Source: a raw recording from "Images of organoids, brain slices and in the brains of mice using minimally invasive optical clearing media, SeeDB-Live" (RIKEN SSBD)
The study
SeeDB-Live is an isotonic, albumin-containing medium that raises the extracellular refractive index to about 1.363, intended to reduce light scattering in living tissue. The collection covers its use in organoids, brain slices and living mice.

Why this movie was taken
It is one of two in vivo voltage-imaging excerpts (layer 5 here, layer 2/3 in the other), both after treatment; neither is an untreated control. A living C57BL/6N mouse was imaged in primary somatosensory cortex, 564 µm deep, through a cranial window after 1-2 h of SeeDB-Live: one two-photon plane, 920 nm. Excitatory neurons (AAV, CaMKII-Cre) express soma-targeted JEDI-2P-Kv, which dims on depolarisation. Left: lightly smoothed fluorescence. Right, same field: brief dimming (-dF/F against a 15-frame running median; black 4% or less, white 20% or more), blurred and multiplied by the mean image, so bright means brief depolarisation or noise and fine shapes come from the mean image. Each panel is 105 x 114 µm. Frames 101-560 of about 5,000, unbinned and selected rather than random; frame rate given only as above 113 Hz, so at most 8.8 ms per frame. Rigid motion was corrected; bleaching and out-of-plane movement were not, so slow brightness changes need not be voltage. No stimulus is recorded; whether the mouse was awake is unknown.

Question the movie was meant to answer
Can fast voltage signals be detected in individual neurons at this depth after SeeDB-Live, and if so where and when?

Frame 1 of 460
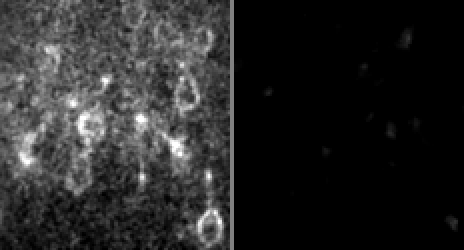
The system is a small group of excitatory neurons in layer 5 of living mouse somatosensory cortex, probably pyramidal cells, which integrate synaptic input over their dendrites and send the cortex's main output to distant targets. Each neuron holds its membrane negative at rest. When input depolarises it far enough, sodium channels open and a spike of about a millisecond follows before potassium channels restore the resting potential. JEDI-2P-Kv sits in the plasma membrane and is anchored near the soma by its Kv targeting motif, so several cells appear as thin rings around dark interiors, and the lowest cell has a short process leading to a bright spot. Compact bright bodies among them may be cells cut at their edges or accumulated indicator. Because the indicator dims on depolarisation, a spike should briefly darken a whole ring, and the experiment asks whether this can be caught 564 µm down, after SeeDB-Live has been applied to reduce scattering.

At this moment no neuron shows a convincing depolarisation. The dimming map holds only faint scattered patches, including one over part of the lowest cell's edge, and none fills a soma. They could be small voltage changes, but photon noise explains them equally well, so the neurons are probably near rest.

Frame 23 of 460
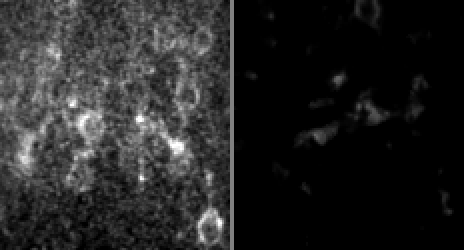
One neuron at the upper edge of the field now gives the first candidate for a whole-soma depolarisation. Its membrane ring has faded into the background, and the dimming map traces most of its outline. A spike or a brief subthreshold depolarisation would do this, because the somatic membrane changes voltage almost as a unit and JEDI-2P-Kv dims all around it. The map is shaped by the mean image, though, so the neat ring is weak evidence by itself.

Other structures dim in the same frame: the compact body above the central neurons, tissue beside the bright central spot, and one side of the pear-shaped neuron. Shared synaptic input could depolarise neighbours together, but such patchy, partial loss more probably reflects noise or slight out-of-plane movement. The lowest neuron's soma stays bright, so this is not a field-wide loss of light. Earlier patches, within at most about 0.2 s, were scattered and did not persist, so no spike is established yet.

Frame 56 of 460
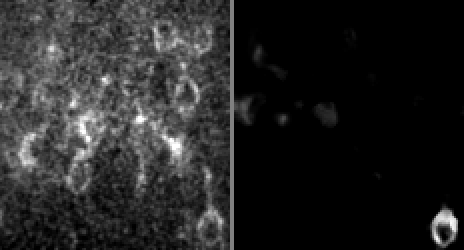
The lowest neuron now gives the first convincing depolarisation. Its JEDI-2P-Kv ring is clearly dimmer than before, and the dimming map lights up almost all the way round the soma, far above any patch seen so far. The ring was still bright five frames earlier, at most about 44 ms, and other somata keep their outlines, so bleaching or a field-wide loss of light cannot explain it. A sudden, near-uniform loss around one membrane is what a spike should produce, probably one action potential or a short burst. A large subthreshold depolarisation is possible, since a frame of up to 8.8 ms cannot resolve the spike's shape.

The central neuron's ring weakens on one side with only a faint map response, which noise could explain, so nothing here shows synchronous firing. The upper-edge candidate is weaker than I suggested: its ring remains hard to see even with the map quiet there.

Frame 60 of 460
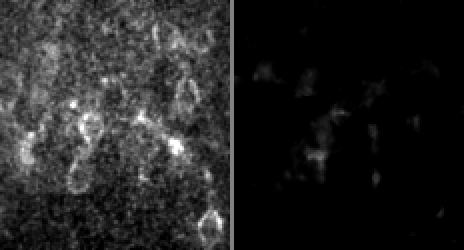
The lowest neuron repolarises almost at once, which strengthens the case for a spike. One frame after the dimming, at most about 8.8 ms, its somatic JEDI-2P-Kv ring is brighter and only a weak patch of the response remains on it. By now the ring is bright again and the map is nearly silent there. Bleaching would not reverse, and a slow drift out of the plane would not end so abruptly. Underneath, sodium channels have probably inactivated and potassium channels restored the resting potential. A single spike or a tight burst would both fit.

The spot on this cell's process dims for the two frames after the soma. A spike should cover those roughly 20 µm in well under a millisecond, so this lag is not conduction time. A lingering local depolarisation is possible, but noise or movement in so small a structure is as likely.

Faint patches over the central pair leave both rings visible, so there is no sign that neighbours followed.

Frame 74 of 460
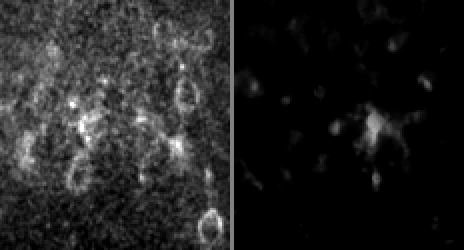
The structure at the bright central spot, beside the lowest neuron's neighbours, may be depolarising, but the evidence is weak. JEDI-2P-Kv fluorescence drops by about 10% at the spot and about 13% in the soma-sized tissue just below it, and the dimming map rises over some 20 µm, including part of the arm toward the brightest body. The map was nearly silent there one frame earlier, at most about 8.8 ms, so the onset is fast enough for a spike in a cell whose soma and proximal dendrite lie here. However, the whole field is about 3% dimmer in this frame, which no single neuron could cause. One frame earlier the spot was about 10% brighter than usual, an equal swing in the direction that depolarisation cannot produce, so photon noise alone can reach this size. No clean somatic ring is visible to darken, and the branching shape is inherited from the mean image.

The pear-shaped neuron's upper membrane dimmed briefly midway through the interval, but only in part, which suggests noise or a small subthreshold change. The lowest neuron stays bright apart from one faint patch, with no sign of a second spike like its first.

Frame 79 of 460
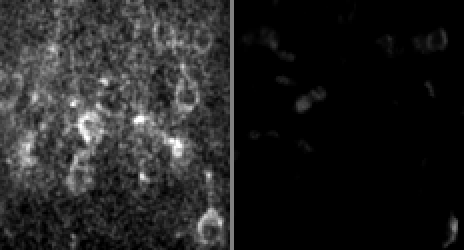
The structure around the bright central spot returns to its usual brightness one frame after its dimming, at most about 8.8 ms, and stays there. Repolarisation after a spike would do this, but so would chance: a photon-noise dip also lasts a single frame, so the quick recovery does not by itself strengthen the case. It does rule out bleaching and a slow drift in focus. With no clear somatic ring, and with the whole field slightly dimmer at the same moment, this stays a possible depolarisation, much less secure than the lowest neuron's spike, where the loss surrounded one membrane.

No other neuron follows with a convincing event. One side of the central neuron's ring weakens briefly and then recovers. The lowest neuron's outer edge dims over the last two frames while the rest of its ring persists. A somatic spike should dim the whole membrane, so noise or a small shift explains that crescent better. A faint ring-shaped response on an upper neuron is too weak to call.

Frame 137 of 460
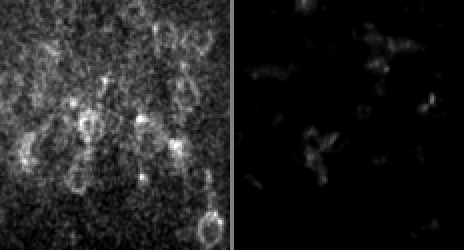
The neurons probably sit mostly near rest over this interval of at most about 0.5 s. In none of its frames does the lowest neuron's JEDI-2P-Kv ring dim all round as it did at its first spike, so it fired no comparable event that these frames could catch. A spike falling between successive scans of the soma could still escape, so this is not proof of silence. Its outer membrane has recovered, so that crescent was transient.

Now weak dimming appears in several places together: where the central neuron meets the cell below it, in tissue near the upper neurons, and on one side of the pear-shaped neuron. The whole field is also about 2% dimmer in this frame. Shared synaptic input could cause small subthreshold depolarisations, but no soma dims all round, so photon noise on a slightly dimmer frame is the simpler reading.

The pear-shaped neuron's lower membrane was already weaker at several earlier moments, with little map response. The relative brightness of neighbouring cells has been changing gradually through this interval, which is too slow for spikes and probably reflects bleaching with a slow focus shift.

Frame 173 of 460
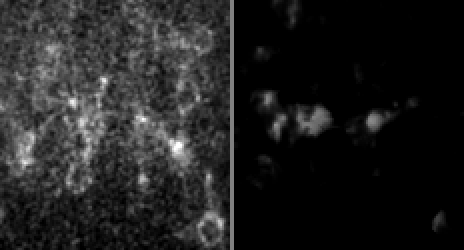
The central neuron and the structure at the bright central spot both lose JEDI-2P-Kv signal for one frame, but this does not establish that two neurons fired together. The central neuron dims by about 8% and the spot by about 10%, and the dimming map also covers patches of tissue to one side, the strongest response of this interval. Shared synaptic input could depolarise neighbouring layer 5 cells at once. Yet each loss is only about half of what the lowest neuron showed at its spike, and the central ring looks broken rather than evenly darkened. The cells keep their positions to within about 0.2 µm, so a sideways jolt of the tissue does not explain it either. The changes lie in one band of the field, so photon noise, perhaps with a brief change in illumination or a small local movement during line-by-line scanning, is the simplest reading. A thin process above the central neuron looks clearer, but only slightly beyond its usual fluctuation. A spike in the central neuron remains possible.

The lowest neuron keeps its ring, with dimming along one edge only. One frame earlier it had dimmed weakly, by about 9%, together with its process; that could be a small subthreshold depolarisation or noise.

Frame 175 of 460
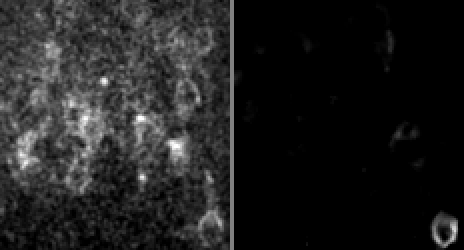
The lowest neuron fires again, 119 frames after its first convincing spike (at most about 1.05 s). Its JEDI-2P-Kv ring was still bright one frame earlier, at most about 8.8 ms, with only a weak edge response. Now the ring has lost about 17% of its fluorescence, nearly as much as at the first spike. The loss surrounds the soma and is strongest along its lower side, while the dimming map is nearly silent over the rest of the field. Rapid sodium entry depolarising the whole somatic membrane would produce this, and a spike or tight burst fits best. The cell has not shifted sideways and its neighbours do not dim with it, so movement is an unlikely cause, although the upper membrane keeps more signal; quick recovery would strengthen the case further.

The central neuron and central spot had already recovered one frame after their joint dimming, and the thin process above the central neuron looks ordinary again. Noise, a spike and a brief movement could all reverse that fast, so the recovery does not decide between them. The two episodes are two frames apart, too little to infer that one neuron drove the other.

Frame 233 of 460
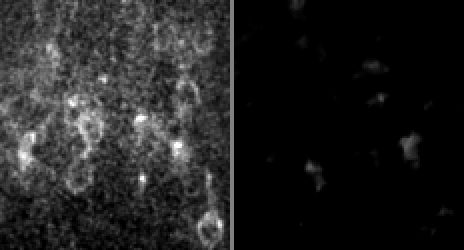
The lowest neuron repolarises quickly after its second spike and shows no third. One frame after the peak, at most about 8.8 ms, its JEDI-2P-Kv ring is still about 9% dim, and a frame later it is fully bright in the same place. Potassium channels restoring the resting potential would do this. A loss that lasts into a second frame outlives a spike of about a millisecond, so a tight burst, or a spike on a short depolarisation, is likely. Its ring never dims all round again in this interval.

The spot on its process dims for three frames, by up to 20%, beginning about five frames after the somatic peak while the soma stays bright. A local dendritic depolarisation is possible, but noise or slight movement of so small a structure could do the same.

The central neuron's ring looks broken ten frames ago, amid patchy dimming that spreads into neighbouring tissue, and is now complete and sharper. Averaged over some twenty frames the ring persists, so this flicker is mainly photon noise and not a change in the cell.

The brightest body and part of the cell below the central neuron now dim together. The brightest body loses about 9%, but it has no resolvable ring and the other cell dims only in part, so noise fits at least as well as voltage.

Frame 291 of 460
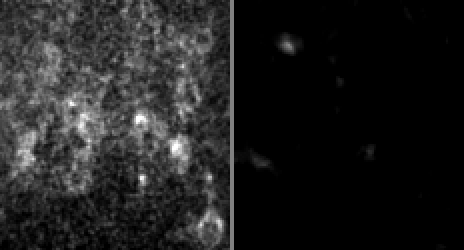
Layer 5 gives no convincing new spike over this interval of at most about 0.5 s. The lowest neuron's ring stays bright throughout: its upper half dims weakly about 21 frames ago, by some 7% for one frame, and its lower membrane is slightly weaker now, both within its usual fluctuation and far below its two spikes. A slower depolarisation could escape the running median, but the dimming map over this cell is silent now.

The central neuron's ring seems to blur, complete itself about 20 frames ago and break up again, and the cell below it likewise gains and loses its ring. Depolarisation dims JEDI-2P-Kv but should not redraw a cell's outline. Averaged over some twenty frames both rings persist and the cells hold their positions, so photon noise at this depth, not pulsing tissue, explains most of the flicker. The central neuron dims by about 9% for one frame three frames ago, mostly along its lower side, a possible small depolarisation that noise could also give.

The strongest response lies on the upper part of an upper neuron whose oval outline was clearer about 20 frames ago. A brief depolarisation is possible, but partial dimming fits noise as well.

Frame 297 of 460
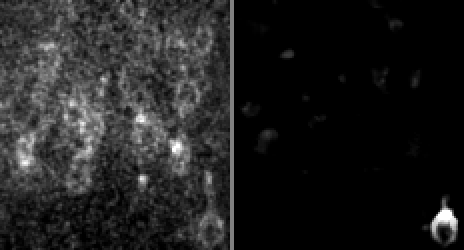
The lowest neuron fires again, as strongly as at its first spike. Its JEDI-2P-Kv ring was bright for the previous five frames, with only a small edge patch one frame ago, at most about 8.8 ms. Now the whole ring has lost about 19% of its fluorescence yet keeps its outline and position, as expected if the membrane depolarised rather than left the focal plane. The dimming map reaches its brightest level over the upper soma, while the rest of the field gives only weak patches. A spike or tight burst fits best, though recovery is still to be seen.

The response extends into the base of the cell's process, so the depolarisation probably spreads into it, but blur could carry somatic signal there.

This comes 122 frames after its second spike, close to the 119 frames between the first two, and the ring does not dim all round at any time between. Two similar intervals, each at most about 1.1 s, hint at pacing but cannot establish a rhythm. The weakened lower membrane in my last note was bright one frame later, so it was a brief fluctuation rather than slow depolarisation. An upper neuron's faint ring-shaped response lasted one frame, too weak to call.

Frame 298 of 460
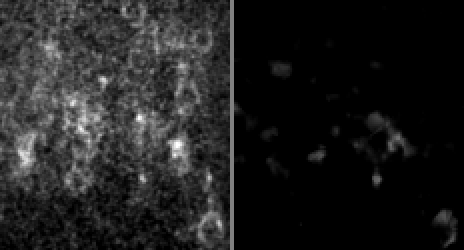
The lowest neuron is already repolarising, which makes a spike or tight burst the best reading of its third episode. One frame after the deep dimming, at most about 8.8 ms, its JEDI-2P-Kv ring has regained more than half of the lost signal in the same place, so lasting focus drift and bleaching are ruled out. Potassium channels have probably pulled the membrane back toward rest. A moderate response remains over the upper soma and one side. In cultured cells JEDI-2P recovers with a time constant of about 1.2 ms near body temperature (PMC13577304), so slow indicator recovery is unlikely to leave it; a short burst, an afterdepolarisation or noise could.

The cell just below the central spot shows a weak possible depolarisation. The dimming map partly outlines a soma-sized ring and the arm toward the brightest body, where fluorescence falls by only about 5%, and the small spot below dims too. That is within the usual frame-to-frame fluctuation, and patches elsewhere dim as well, so noise is the likeliest cause. Its start one frame after the lowest neuron's peak is too little to show that one cell drove the other.

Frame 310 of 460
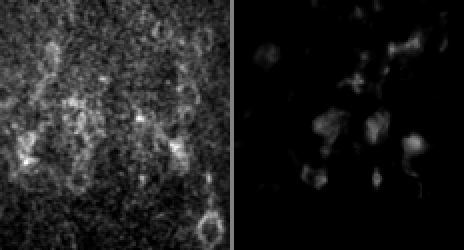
The cell below the central neuron gave the best sign of a second active neuron, five frames ago. Its JEDI-2P-Kv ring dimmed by about 18% all the way round for one frame, at most about 8.8 ms, and was back the next, close to the loss at the lowest neuron's spikes. A spike would do this, but the cell is faint and it happened once, so it is only a candidate.

The lowest neuron's upper soma and process base still responded three frames after the third peak, at most about 26 ms, as an afterdepolarisation or weak second spike could make them; noise could too. Its process then dimmed along its length, by up to 25%, eight to ten frames after the peak while the soma stayed bright, so a local dendritic depolarisation or a small movement of the process is possible. The pear-shaped neuron dimmed by about 9% eight frames ago and recovered at once.

Now the central neuron, the cell below it, the central spot and the brightest body dim together by roughly 8-11%, and the whole field by over 2%. The cells hold their positions, and the apparent new outline of an elongated upper cell is no brighter than usual, so photon noise on a dimmer frame fits better than tissue movement or joint firing. The lowest neuron stays sharp and bright.

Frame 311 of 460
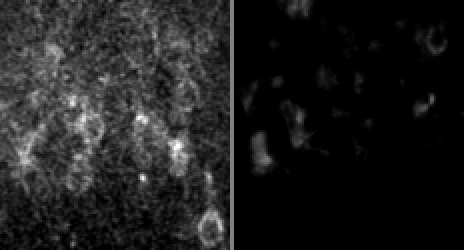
The joint dimming ends within one frame, at most about 8.8 ms, so it was too brief for a lasting change in these cells. JEDI-2P-Kv has returned to the central spot and the brightest body, where the dimming map is now nearly silent, and the central neuron and the cell below it form clearer rings than before. Repolarisation could restore brightness this fast, but one noisy frame would end in the same way. The cells stay in place, so there is no sign of a tissue jolt.

The strongest response now covers the bright neuron beside the central pair, on the side away from the brightest body. Its soma has dimmed by about 10%, roughly half the loss at the lowest neuron's spikes, so a spike or a smaller depolarisation is possible. Arm-like processes stand out above and below it, but they are not measurably brighter than usual; they probably look sharper because the soma between them is dimmer, or through noise. The lowest neuron keeps its ring with no response, so it shows no sign of firing.

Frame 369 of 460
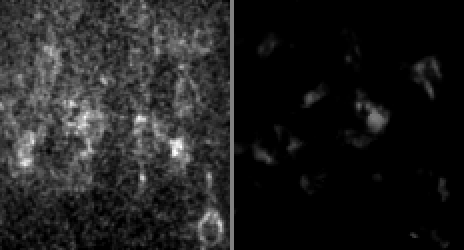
The central spot loses JEDI-2P-Kv signal over three frames, by about 9%, 15% now at its deepest point, which gives this interval's strongest response. The loss began one frame ago, at most about 8.8 ms. A decline spread over consecutive frames is less likely to be chance than a single dip, so a local depolarisation is possible, but a small local movement is too, and no somatic ring is resolved here. Weaker patches lie on the compact body above the central neurons, the bright neuron beside them and the top of the pear-shaped neuron, and the cell below the central neuron is about 10% dimmer. These are close to the usual fluctuation. The cells hold their positions and the elongated upper cell is no brighter than usual, so nothing shows that the tissue as a whole moved.

The bright neuron recovered one frame after its strong dimming, which fits noise or a brief depolarisation.

The lowest neuron shows no fourth spike: its ring does not dim all round in any frame of this interval of at most about 0.5 s, and only faint patches lie on its process and edge now.

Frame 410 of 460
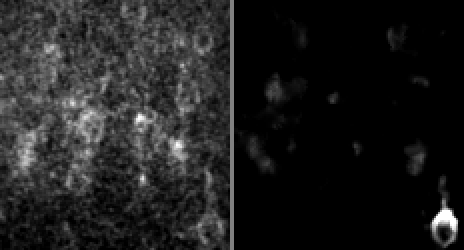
The lowest neuron fires again, its fourth episode and its deepest. Two frames ago, at most about 18 ms, its JEDI-2P-Kv ring was near its usual brightness. One frame ago it had already lost about 11%, and now it has lost about 23% and faded close to background, but keeps its place. The central neuron's ring remains clear, so bleaching or a field-wide loss of light cannot explain it. Sodium entry depolarising the entire soma, as a spike or tight burst, fits best. Onset over two frames is longer than a single spike of about a millisecond, so the cell probably fired a short burst or a spike on a rising depolarisation. Recovery is still to be seen.

The response weakens along the process, which stays partly visible. Depolarisation may spread into it, but blur and sparser soma-targeted indicator prevent a comparison of voltages.

The four episodes lie 119, 122 and 113 frames apart, each at most about 1.1 s, and the ring does not dim all round at any time between them. A slow network rhythm or breathing-linked input could pace them.

Neighbours show only patchy dimming, including part of the brightest body, with no convincing joint firing. A response band crossing the central neurons about 21 frames ago came with no measurable shift of the cells and is probably noise or a brief change in illumination.

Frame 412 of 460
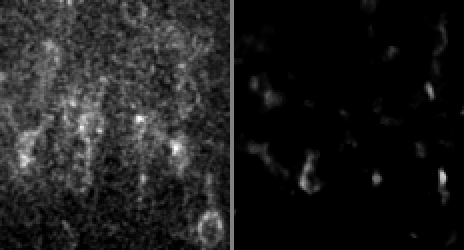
The lowest neuron's soma repolarises, so its fourth episode is best read as a short burst or a spike on a brief depolarisation. One frame after the peak, at most about 8.8 ms, its JEDI-2P-Kv ring is still about 7% dim, with most of the response on one side. A frame later the ring is complete in the same place and the dimming map over the soma is almost silent, as expected if potassium channels have restored the resting potential.

The process lags behind. Its base stays dim for the frame after the peak, and the spot at its far end dims by about 12% and then 20% as the soma recovers. In rat layer 5 neurons spikes travel back along the dendrite at about 0.7 m/s (PMC3812867), which would cover this distance in well under a millisecond, so the lag is not conduction time. Similar late dimming followed the first spike, so a dendritic depolarisation that outlasts the somatic spike is possible. Noise or slight movement of so thin a process remains a serious alternative: the small spot below the central spot dims by about 14% over the same frames, and the cell below the central neuron now dims along one side, although the cells as a whole hold their positions. No neighbour fires convincingly.

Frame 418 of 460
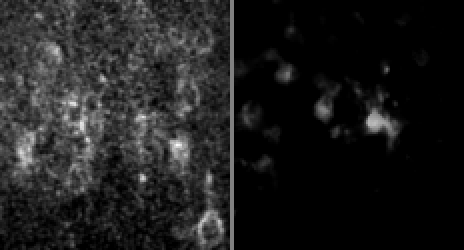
The structure at the bright central spot may be depolarising again. Its JEDI-2P-Kv signal was strong until it lost about 8% one frame ago; now it has lost about 16%, the deepest dip there so far, and the dimming map peaks over it and part of the arm toward the brightest body. The onset is fast enough for a spike, and dimming that builds over two frames is less likely to be chance than a single dip. However, no somatic ring is resolved here, the whole field is about 2% dimmer, and the central neuron dims by about 5%, within its usual fluctuation. Apparent changes in other outlines, including the elongated upper cell and the pear-shaped neuron, are also within noise, and the cells hold their positions. Tissue movement is therefore not shown, although a small local one could still dim the spot. A spike, a smaller depolarisation and local movement cannot be separated.

The lowest neuron's soma stays bright and quiet after its fourth spike. The late dimming on its process fades within two frames, while the small spot below the central spot recovers over the same time. That shared timing weakens the case for a lingering dendritic depolarisation.

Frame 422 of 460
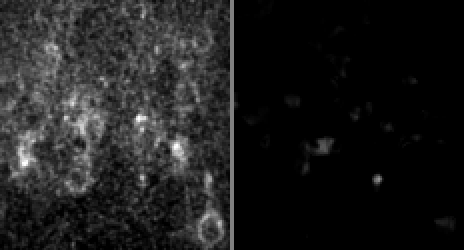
The joint dimming ends with no convincing new spike. JEDI-2P-Kv signal returns to the central spot in stages: it is still about 9% dim one frame after its peak, about 4% dim the next, and close to normal now. In cultured cells the indicator itself recovers within a few milliseconds (PMC13577304), so slow indicator recovery would not stretch over these frames; a depolarisation longer than one spike or a small local movement could. The response also appears on the central neuron, which dims by about 8% for one frame three frames ago, and then more weakly elsewhere, within the range of noise. The central neuron and the cell below it now look like clear rings again, with a modest response only where they meet.

The small spot below the central spot dims abruptly two frames ago by about 30%, to the map's strongest response, and is still about 16% dim now. If it is a dendrite cut across, a local depolarisation could last these three frames, at most about 26 ms. However, a structure only a few micrometres wide loses light with a tiny local shift, even though the cells around it hold their positions.

The lowest neuron stays bright, with only a faint edge patch.

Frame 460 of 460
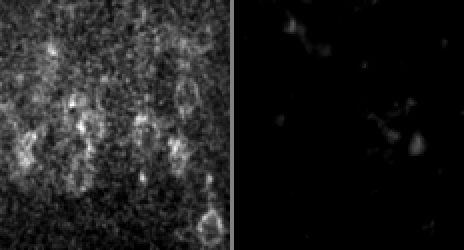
The lowest neuron probably stays near rest to the end of the excerpt. Its JEDI-2P-Kv ring does not dim all round in any remaining frame, and only weak edge responses appear, so there is no fifth event like the other four. The movie ends 50 frames after the fourth, too soon to test the spacing of 113-122 frames. The spot on its process dims twice while the soma stays bright, once by about 20% some 36 frames after the fourth spike, so such dimming need not follow a spike, which further weakens my case for a lingering dendritic depolarisation.

Elsewhere, the pear-shaped neuron dims by about 12% for one frame 14 frames ago, unevenly around its ring, while the central neuron dims by about 8%. This is a candidate for a brief depolarisation, less complete than the lowest neuron's events. The tissue below the central spot dims by about 13% twice, too locally to assign to a soma. The changing look of the central spot's arm and of the central and pear-shaped outlines is mostly photon noise, since the cells hold their positions. The brightest body dims partly now, and an upper neuron dimmed locally six frames ago; neither establishes a spike.

Fast, reversible somatic signals are thus detectable at 564 µm in one neuron, convincingly four times. Without an untreated control, this cannot show how much SeeDB-Live contributed.

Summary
Layer 5 excitatory neurons rest at a negative potential, integrate synaptic input and spike when sodium channels open. Potassium channels then repolarise them. JEDI-2P-Kv in the somatic membrane reports depolarisation by dimming, so a spike should briefly fade a whole ring. Across at most about 4.1 s, only the lowest neuron does this repeatedly, at frames 56, 175, 297 and 410 (at most about 0.5, 1.5, 2.6 and 3.6 s). Its ring loses about 19, 17, 19 and 23% of its fluorescence in place, then largely recovers within one or two frames, at most about 18 ms. Spikes or tight bursts fit best; the loss that spreads over two or three frames around 175, 297 and 410 favours a short burst or a spike on a brief depolarisation. No other frame shows its ring dimming all round. Other cells dim partly or together, for example at frames 74, 173, 310 and 418, by about half as much. Cells shift by less than about 0.2 µm and brightening is as large as dimming in most of them, so photon noise, with small field-wide fluctuations, explains most of this better than tissue movement; slow focus drift and bleaching act over about a second. The best single candidates elsewhere are the cell below the central neuron at frame 305, dimming about 18% all round, and the pear-shaped neuron at frame 446. The other neurons were not shown to be silent.

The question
Yes, for one identifiable neuron at 564 µm, the lowest cell, at frames 56, 175, 297 and 410, with recovery by frames 57-58, 177, 298-299 and 411-412. The response is somatic and sometimes reaches the process base. Layer 2/3 neurons in the companion excerpt show similar one-frame losses of about 15-30%. For the central spot (frames 74, 369, 418) and other neurons, noise, local movement and real voltage cannot be separated. Individual spikes within a burst are not resolved, spikes between successive scans of a soma may be missed, and without electrophysiology the events are inferred spikes. The excerpt was selected and has no untreated control, so it shows neither typical performance nor SeeDB-Live's contribution.

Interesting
First, the lowest neuron's episodes lie 119, 122 and 113 frames apart, each at most about 1.1 s, with no other event between. Random firing would give three intervals this even only about once in 800 times. A slow cortical rhythm or breathing-linked input could pace it. Confidence is low with three intervals from a selected excerpt; the full 5,000 frames, with local field potential and respiration recorded, would test it.

Second, the spot on its process dims for two or three frames, by about 20%, soon after each somatic event (beginning one, five, eight and one frames after the peak), but also once alone near frame 446. The soma is bright or recovering each time. A dendritic depolarisation outlasting the somatic spike, or slight movement of a thin process, could do this; conduction time and the indicator's roughly 1 ms recovery (PMC13577304) are too short. Confidence is low; faster line scans along the process with patch recording would separate these.

Third, no neighbour convincingly fired with this neuron, although its neighbours lie within about 100 µm and show no average dimming at its four events beyond noise. That could mean sparse, independent firing, or differences in cell type or input. Confidence is low, because faint or blurred neighbours may hide spikes. Motion-corrected volumetric imaging with a co-expressed voltage-insensitive reference, then cell-type labelling, would test it.

